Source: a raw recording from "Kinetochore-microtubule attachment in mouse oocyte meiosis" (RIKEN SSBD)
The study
The authors ask how the stability of kinetochore-microtubule attachments is regulated in space and time during meiosis I in mouse oocytes, looking at Aurora B/C kinase and the phosphatase PP2A-B56.

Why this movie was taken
It is one recording from a set of oocytes expressing mNeonGreen-Nsl1, PP2A-B56ε-mNeonGreen or PP2A-B56ε-mNeonGreen-Nsl1. Nsl1 is a kinetochore protein, so the double fusion was presumably designed to place the phosphatase at kinetochores, with the others for comparison (inferred from the construct names). Which construct this oocyte had is not recorded. Left panel: confocal fluorescence, maximum projection of 17 planes 1.5 µm apart; green is the fusion, magenta is H2B-mCherry (chromosomes). Right panel: transmitted light, middle plane only. The field is 30 µm, 0.068 µm per pixel; 60 frames about 15.1 min apart, 0 to 891.3 min. The stage at the first frame is not recorded. Four frames are missing and black. Whole-field jumps are probably microscope re-centring. Contrast is fixed per channel for this movie alone, so weak green may be mostly background; bleaching is uncorrected. Projection hides depth.

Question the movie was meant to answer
How do the chromosomes and the green fusion behave over time in this oocyte, and, across the set, does chromosome behaviour depend on the fusion expressed?

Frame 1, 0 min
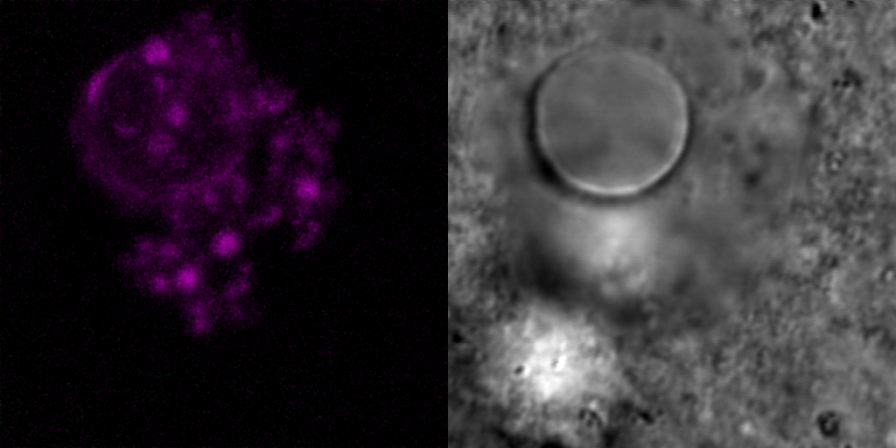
This is a fully grown mouse oocyte in prophase I, arrested or only just released, with its chromosomes enclosed in the germinal vesicle (GV), the large oocyte nucleus. H2B-mCherry shows chromatin that is not yet resolved into separate bivalents: diffuse clumps and strands spread over about 20 µm, with brighter foci that are probably clustered pericentromeric heterochromatin. Some chromatin forms a shell around the nucleolus, the smooth 10 µm sphere in transmitted light, and foci that seem to lie inside it probably sit above or below it in the projection. Such a perinucleolar shell is known from oocytes that are competent to mature. The smooth zone beside the nucleolus, set against granular cytoplasm, fits an intact GV.

When arrest is released, Cdk1 activation normally breaks down the GV, the bivalents condense, and an acentrosomal spindle assembles. Kinetochores, which include Nsl1, first make unstable microtubule attachments; Aurora B/C phosphorylation keeps these correctable, and PP2A-B56 opposes it to stabilise them. Cohesin cleavage then separates the homologues, one set going to the polar body. Targeting phosphatase to kinetochores would test whether attachments stabilise too early.

The fusion is not yet detectable anywhere, so it may be weakly expressed or not recruited at this stage; the construct cannot be inferred.

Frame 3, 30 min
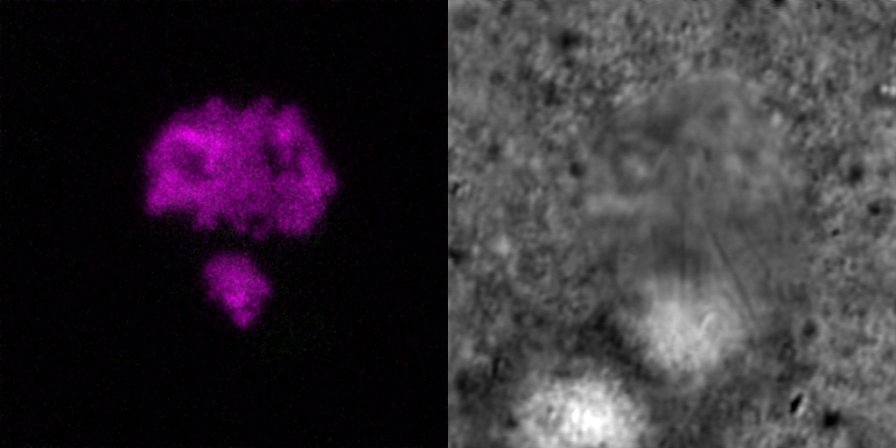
The oocyte has resumed meiosis: its germinal vesicle broke down between 15 and 30 min. At 15 min the envelope still had a clear outline and the nucleolus was intact. By 30 min both are gone, leaving a smooth zone that cytoplasmic granules have not yet filled. Cdk1 activity probably drove both lamina and nucleolar disassembly. As breakdown usually takes about an hour or more after release, the oocyte was probably already leaving arrest at 0 min.

The chromatin lost its perinucleolar shell and drew in from about 20 µm to a 13 µm mass, with a separate 5 µm clump. Brighter H2B-mCherry fits denser packing, probably condensin-driven condensation plus collapse once the envelope stopped holding the chromatin apart. Bivalents are still unresolved. Fine streaks in the cleared zone could be envelope folds or early microtubule bundles.

The fusion, undetectable at 0 min, filled the intact germinal vesicle diffusely at 15 min, then mostly dispersed by 30 min, leaving a faint haze over the chromatin. That is what a soluble nuclear protein does when the envelope opens; whether the earlier rise was import or new synthesis cannot be told. It forms no kinetochore foci yet.

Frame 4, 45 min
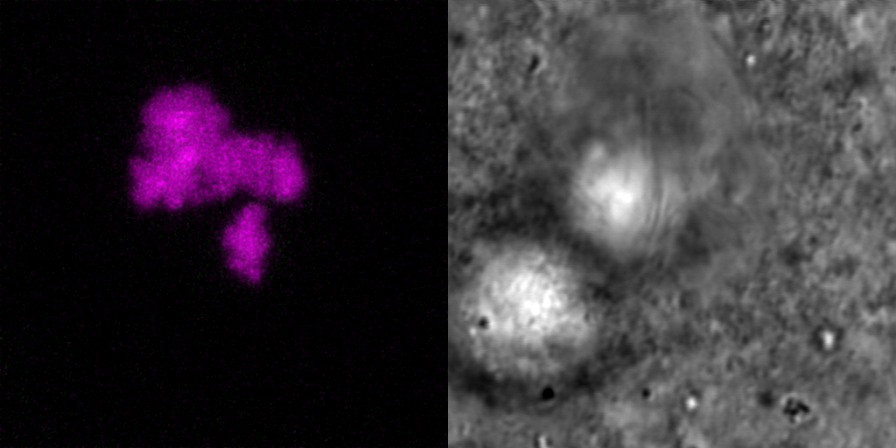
The oocyte is still gathering its chromosomes after germinal vesicle breakdown. The main H2B-mCherry mass has gone from a broad 13 µm patch to a more compact, lobed one about 12 µm across, with a thick lobe and a narrower arm. The separate clump has narrowed and now almost touches that arm. Continued condensation probably explains part of this. Early microtubules growing around the chromatin, or actin, could also be pulling the clump inward, as both are known to gather chromosomes in oocytes. However, rotation of the mass in depth could also change its outline and hide a remaining gap.

Curved streaks persist in the cleared nuclear zone, close to the chromatin, so they are not fleeting. They could still be envelope folds or filament bundles, and no bipolar spindle is recognisable. Individual bivalents remain unresolved and the fusion still forms no kinetochore foci, so nothing can yet be said about attachments.

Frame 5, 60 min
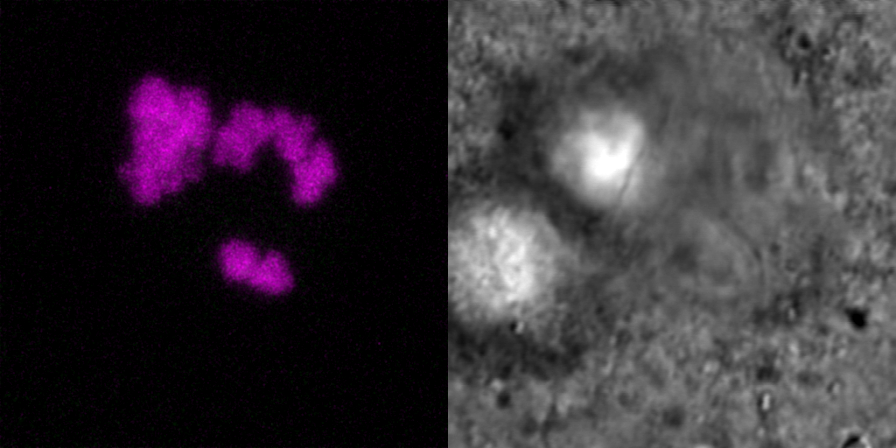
The chromosomes are no longer drawing together but are opening out into separate groups. The arm has become a beaded arc about 8 µm long that almost separates from the thick mass, and the clump has moved off from it, leaving a gap of a few micrometres. The whole set now spans about 15 µm, up from 12-13 µm. My suggestion that the clump was being pulled inward is therefore weakened: that approach was short-lived or partly an effect of rotation in depth.

Knobs 2-3 µm across in the arc and clump are probably bivalents starting to resolve as condensation continues, though the thick mass is still fused. The groups partly surround a chromatin-free centre. In other mouse oocytes, microtubules growing after breakdown push chromosomes outward around a microtubule ball, so this could be the start of that, but tubulin is unlabelled and no spindle outline is visible.

Most streaks in the cleared zone have faded. The fusion now gives a few faint specks on the clump and the thick mass, just above noise, which may be the first kinetochore loading.

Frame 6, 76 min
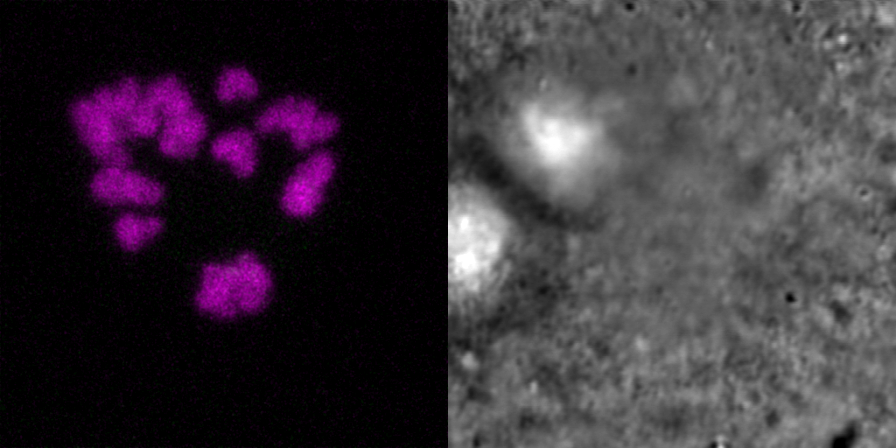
The oocyte is resolving its chromosomes into separate bodies while they move apart. The thick mass that was fused at 60 min has broken up, with two pieces now free beside it, and the arc has split into several discrete bodies. The smallest, 2.5-4 µm long with smooth edges, are probably single bivalents. Others, including the remaining 9 µm mass and the clump, must still hold several, since a mouse oocyte has 20. Condensin-driven compaction probably supplies the individualisation.

Compaction alone would not spread the set from about 15 to 17-18 µm. The chromosomes now lie in an irregular ring around a chromatin-free centre roughly 8 µm wide, which strengthens the idea that a growing microtubule ball is pushing them outward. Tubulin is unlabelled, so passive dispersal or rotation in depth could still contribute. The cleared zone shows no spindle outline, and its last fine streak is gone.

The fusion now forms a short row of faint foci on the isolated clump, along the edge facing the chromatin-free centre. This is probably early kinetochore recruitment, with those kinetochores turned inward; most other chromosomes still lack clear foci.

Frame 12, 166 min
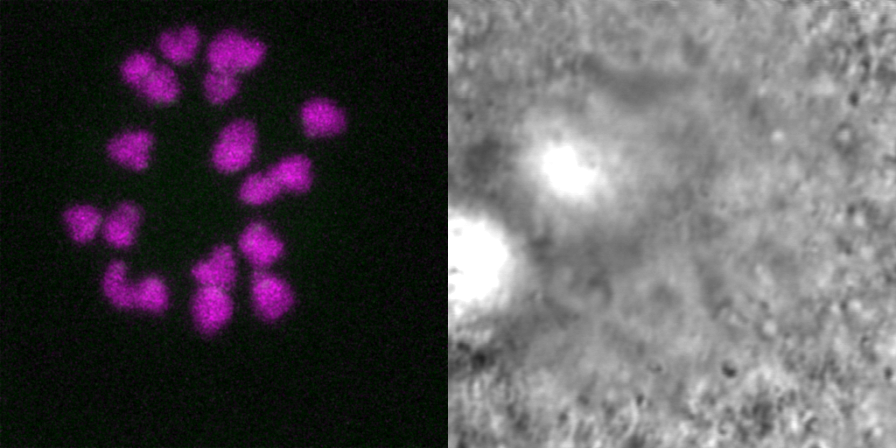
The oocyte has now individualised most of its chromosomes and holds them around a central space, a prometaphase arrangement before alignment. By 91 min the remaining large masses were breaking up. By 121 min most bodies were separate and the set had lengthened to about 20 µm. At 166 min I count roughly 18 compact bodies, most 2.5-3 µm across. Allowing for overlaps, that fits 20 bivalents.

From 121 min onward the layout changes only slowly, with many neighbours staying together to reach about 20 by 18 µm. Persistent spacing argues against free dispersal and fits chromosomes supported on a microtubule ball, possibly by chromokinesin pushing and lateral kinetochore contacts. The ring may be the projection of a shell. No metaphase plate has formed, and no spindle axis can be identified.

The fusion has been recruited to kinetochores: faint foci sat on most chromosomes by 121 min, and at 166 min about 44 lie on or beside them with none in the surrounding cytoplasm, close to the 40 sister-kinetochore pairs of 20 bivalents. Most lie on the side of their chromosome facing the centre, so kinetochores point toward the presumed microtubule ball while arms point out. A diffuse fusion haze also fills that centre. The overall brightening at 166 min affects every channel, so it does not show increased expression.

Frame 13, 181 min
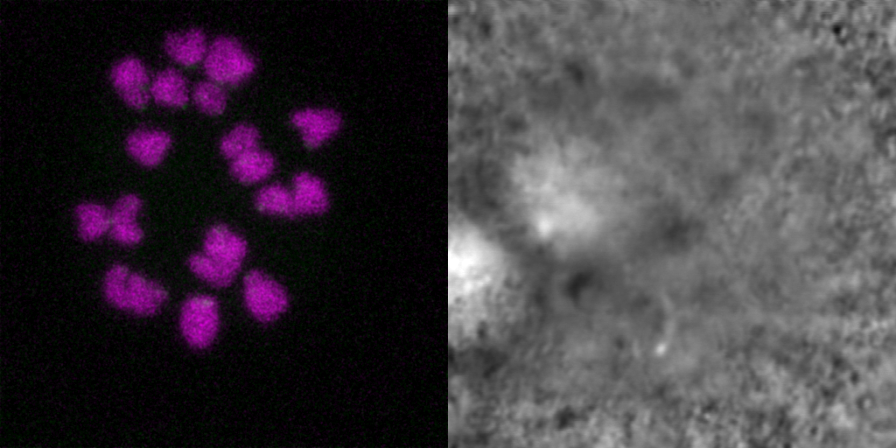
The oocyte is still in prometaphase, keeping its bivalents around the same open centre while individual bivalents shift and turn locally. The set remains about 21 µm long and 17-18 µm wide, and most bodies moved only 1-2 µm. One at the ring's edge moved about 2.5 µm to join a neighbour, whose former partner drew away. Several bodies changed outline: an oval one became notched, and an elongated one now shows two lobes. These could be bivalents turning, or overlapping pairs shifting in depth. Local motion within a stable layout fits lateral, still-changeable microtubule contacts, though attachments are not visible. There is no sign of congression.

The fusion remains at kinetochores as about 40 faint foci on or beside the chromosomes, with almost none elsewhere, and most still face the ring's centre. Its level there is unchanged since 166 min; only the overall brightening of that frame has gone. The inward-facing kinetochores support the picture of bivalents held on the surface of a microtubule ball, but the construct cannot be read from this.

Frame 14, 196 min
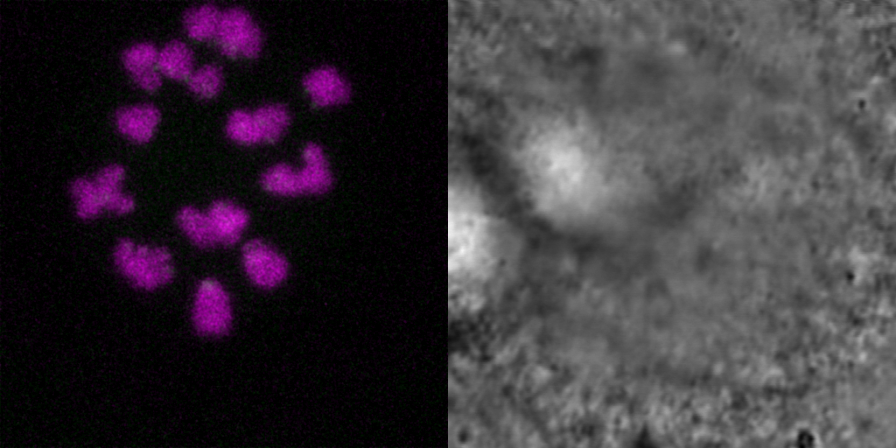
The oocyte stays in prometaphase, with its bivalents turning in place around the same open centre rather than congressing. The chromosomes and the nearby cytoplasmic features moved together by about 1.7 µm, so that shift is drift or re-centring. Relative to the set, most bodies moved about 1 µm or less, and the layout remains roughly 22 by 17-18 µm.

The clearest change is reorientation: the touching pair near the centre swung from steeply oblique to nearly end-to-end across the ring, a second central pair also turned, and one rounded body became a narrow arm about 3 µm long. That arm may be a bivalent turning edge-on or being stretched; projection cannot separate these. Pivoting in place fits changing lateral microtubule contacts, though overlap in depth could contribute.

The fusion still marks most chromosomes with one or more discrete foci, nearly 50 in all, and the great majority face the ring's centre. The bivalents therefore pivot while keeping their kinetochores toward the presumed microtubule ball, as expected of chromosomes gripped there with their arms pushed out. The signal is too weak to compare levels between bivalents.

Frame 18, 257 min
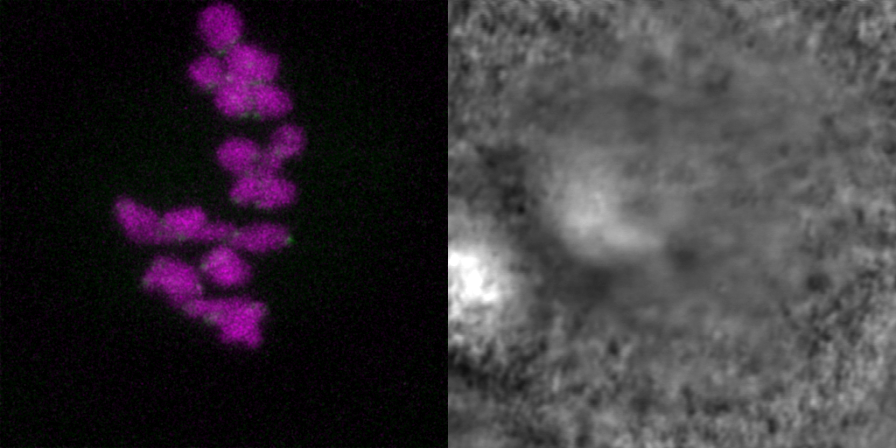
The oocyte has turned its open chromosome ring into a band, probably as its spindle becomes bipolar. The ring was still about 18 µm wide at 227 min and tightened only slightly by 242 min. By 257 min the bivalents form an irregular band about 23 µm long and the central space has closed, most of this within the last 15 min. The band is 8 µm wide in its narrower half and up to 12 µm where bodies still trail to one side. In other mouse oocytes, chromosomes on the early spindle form such a prometaphase belt before congressing. However, the nearly unchanged length would also fit a ring tipping edge-on, and unlabelled tubulin leaves this open.

Several bodies now lie lengthwise across the band, as expected of bivalents pulled along a spindle axis. Fusion foci mark nearly all the chromosomes, and one sits clearly at a bivalent's outward tip. The foci are no more numerous than at 196 min, but the fusion on chromosomes has roughly doubled, so kinetochores are still gaining it as the band forms. This does not identify the construct or show stable attachment. The band is not yet a tight metaphase plate.

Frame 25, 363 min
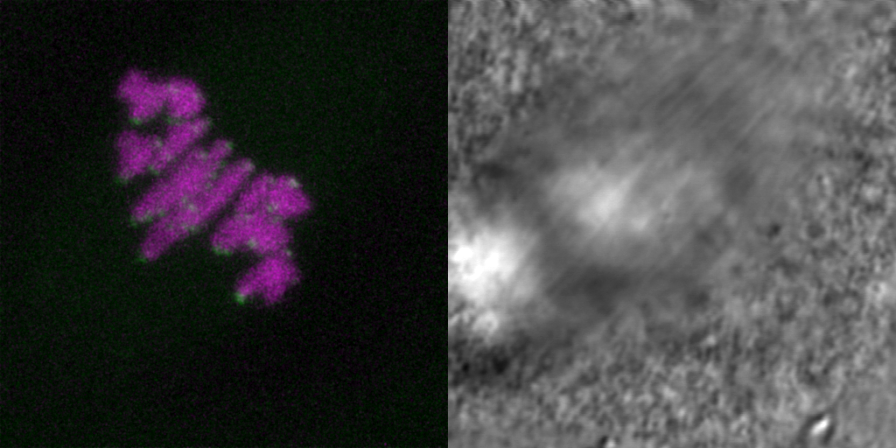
The oocyte has aligned its chromosomes into a metaphase I-like plate, after first scattering some along the spindle axis. The 257 min band loosened by 272 min, so it was not steady congression; by 287-302 min single bodies lay about 8-11 µm from the band's midline on opposite sides, and at 317 min one was nearly 12 µm away. Most had joined by 332 min, when two still flanked the band, and no outliers remained by 347 min. Such excursions fit bivalents carried poleward by one-sided attachments, then corrected and congressed.

Bivalents now lie parallel across a roughly 18 µm plate, several stretched to about 7 µm, though overlap may lengthen some. Fusion foci mark opposite tips of many, as expected of bioriented homologous kinetochores pulled apart while chiasmata hold. Fine striations parallel to them in transmitted light are probably spindle fibres, favouring a bipolar spindle over the tipped ring I considered.

The foci number no more than at 257 min, but fusion on the chromosomes has again more than doubled, some of it now spread faintly along the arms. Kinetochores thus went on accumulating the fusion while alignment was achieved; if it carries phosphatase, that would favour more stable attachments, but the construct is unknown. Some bodies remain staggered, and homologues have not separated.

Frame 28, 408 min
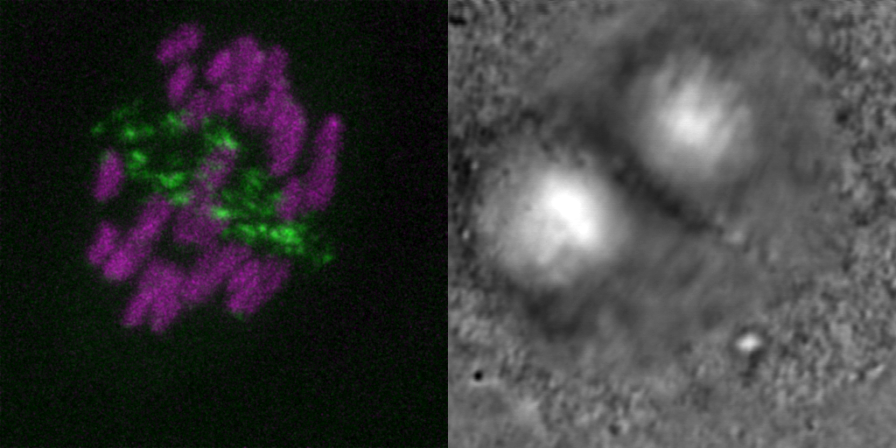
The oocyte has entered anaphase I, and its homologues have parted within the last 15 min. At 378 and 393 min the bivalents still held a crowded plate with fusion foci at many tips. By 408 min H2B-mCherry shows two groups of rod-like bodies about 11 µm apart, probably homologues, each a pair of sister chromatids. APC/C-driven loss of securin and cyclin B, followed by separase cutting arm cohesin, is the expected trigger. One or two bodies still span the gap, either lagging or overlapping in depth.

The fusion has moved to patchy, fibre-like streaks in an 18 µm band between the groups, probably central-spindle microtubules; a dark line there in transmitted light fits this. At the kinetochores only a few faint foci remain. In human cells PP2A-B56 binds the kinesin KIF4A to regulate the anaphase central spindle [PMC7108865], whereas Nsl1 should stay at kinetochores. The midzone signal argues against Nsl1 alone, and the loss from kinetochores tentatively favours PP2A-B56ε without Nsl1, the first real clue to the construct; the double fusion is not excluded. No polar body is visible yet.

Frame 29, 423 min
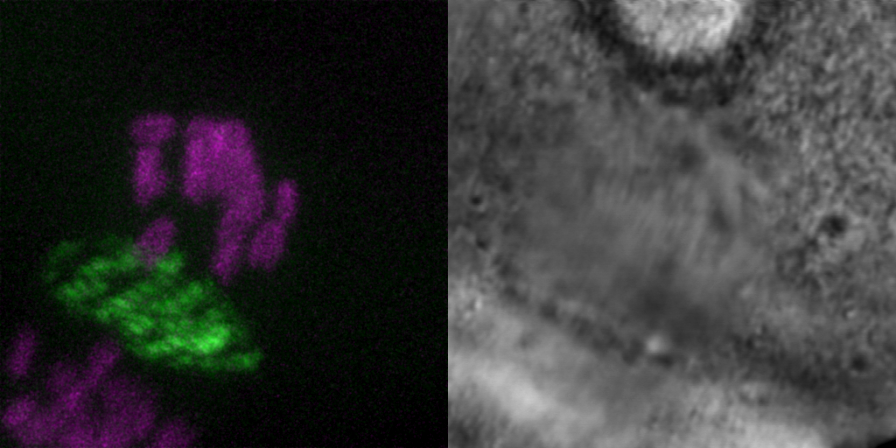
The oocyte has progressed through anaphase I, pulling its homologue sets apart from about 11 µm to at least 18 µm, while a well-ordered central spindle forms between them. The set on the far side of the midzone is partly outside the field, so the distance is a minimum. Poleward shortening and midzone sliding could both contribute, but without labelled poles they cannot be separated. No H2B-mCherry now crosses the band. One chromosome still trails at its edge, so at least most of the bodies spanning the gap at 408 min were delayed or overlapping, not permanently stuck.

The fusion has brightened, its total in the midzone rising by well over half, and gathered from patchy streaks into a dense band of short, roughly parallel rods, about 16 µm long and 6-7 µm wide, probably bundled antiparallel microtubules. Falling Cdk1 activity is known to promote such assembly. The chromosomes no longer carry fusion foci. This makes Nsl1 alone still less likely, though the PP2A-B56ε-Nsl1 fusion remains possible.

A granular boundary now lies along the band beside the departing set. It could be cortex near a forming polar body, but no clear furrow is visible.

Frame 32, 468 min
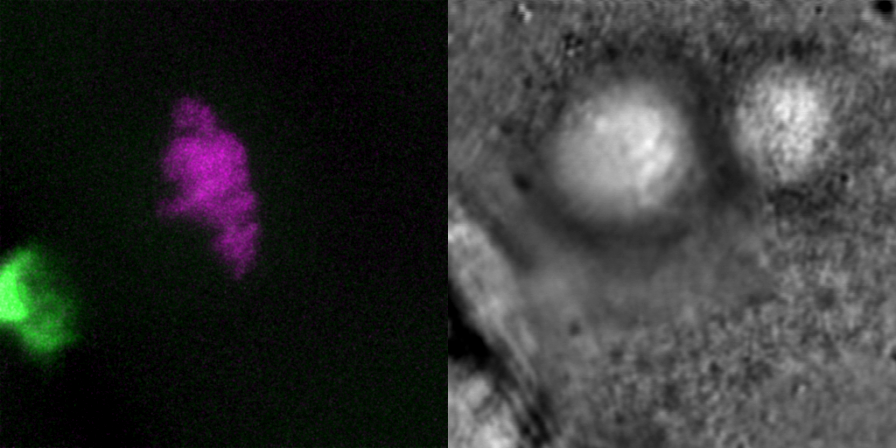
The oocyte has probably completed most of first polar body cytokinesis. The cortical ring seems to have squeezed the central spindle into a midbody: between 423 and 438 min the fusion-labelled band narrowed from about 16 to 6-7 µm across, and its separate rods merged into one very bright arc. The total fusion there did not rise, so bundling at the midzone concentrated existing protein. At 438 min scraps of the other chromosome set lie beyond the midbody, and a cell boundary runs through it, placing the polar body on that side. By 453-468 min the signal is a cup, partly outside the field, bulging away from the retained chromosomes, with a dimmer lobe toward them. Mouse oocyte midbodies form such a cap, bulging toward the polar body in early telophase I [PMC10654508]. Abscission cannot be seen.

The retained chromosomes clustered by 453 min, and the earlier laggard is no longer separate. Their distance from the midzone grew from about 10 to 15 µm. By 468 min the cluster had lengthened to about 13 µm, with ragged ends, perhaps as the meiosis II spindle begins to form, or through rotation. The chromosomes still show no kinetochore foci, only a faint haze, and no nucleus is recognisable around them.

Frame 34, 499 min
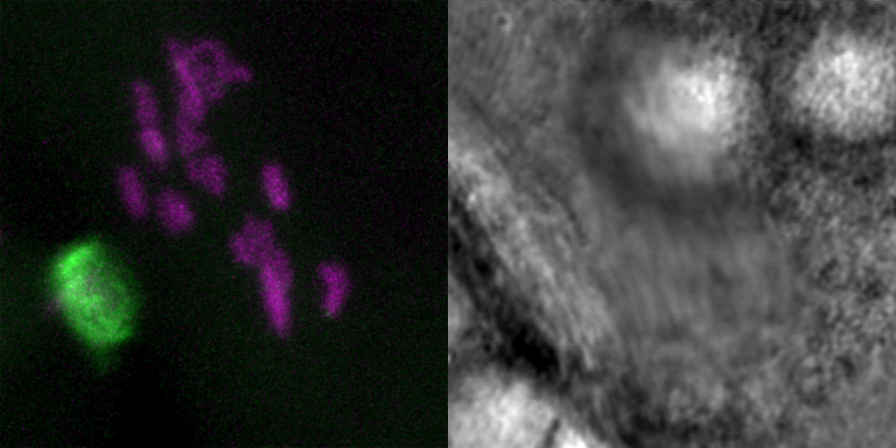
The oocyte has gone straight into prometaphase II, with its retained chromosomes re-spacing on what is probably the new meiosis II spindle. The cluster, about 13 µm long at 468 min, first shed a few bodies at its ends and sides. By 499 min it had opened to roughly 23 by 12 µm, too large a change to be rotation alone. About a dozen bodies can be told apart, with others still overlapping among the 20 sister pairs expected.

Many are 2.5-4 µm rods lying roughly parallel, and matching striations in transmitted light probably mark spindle fibres. Microtubule forces on changeable attachments would spread and align them this way; re-rising Cdk1 activity would drive the new spindle. No plate has formed.

The fusion-labelled cup has rounded into an oval about 5 by 7.5 µm with its total signal unchanged, so the midbody structure persists but its bright arc has loosened. In other mouse oocytes the midbody cap also disappears by late telophase I [PMC10654508]. On the chromosomes the fusion gives only a few faint specks, far fewer than the sister pairs, so attachment state is unreadable.

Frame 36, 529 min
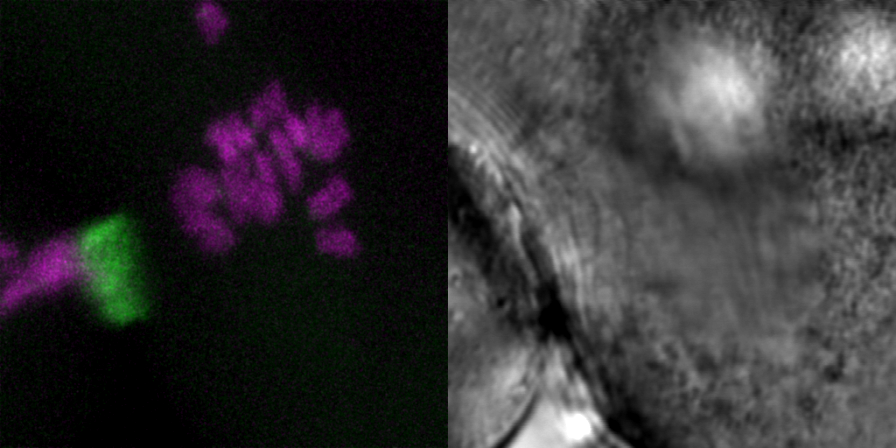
The oocyte is gathering its prometaphase II chromosomes into a band, with excursions like those before its first plate. The spread set contracted to a roughly 12-13 µm main group by 514 min, leaving three bodies about 6 µm away. By 529 min two bodies, probably from that trio, border the group, while another lies several micrometres off its opposite side. Many rods lie parallel across the band, close to the striation direction, so the outliers probably travelled along the spindle before correction and recapture. The band is not yet a tight plate.

From 514 min a drawn-out tongue of H2B-mCherry chromatin reaches the outer face of the fusion-labelled midbody, which sits at the oocyte's boundary. This makes first polar body extrusion clearer, although abscission remains unproven. Residual midbody microtubules may tether the tongue or pull it.

The midbody keeps its size, about 4.5 by 7 µm, but its total fusion signal has dropped by more than a third since 499 min, perhaps as its microtubules thin out, though bleaching or a shift in depth could contribute. Weak fusion patches are reappearing on several chromosomes, not yet resolved as kinetochore foci.

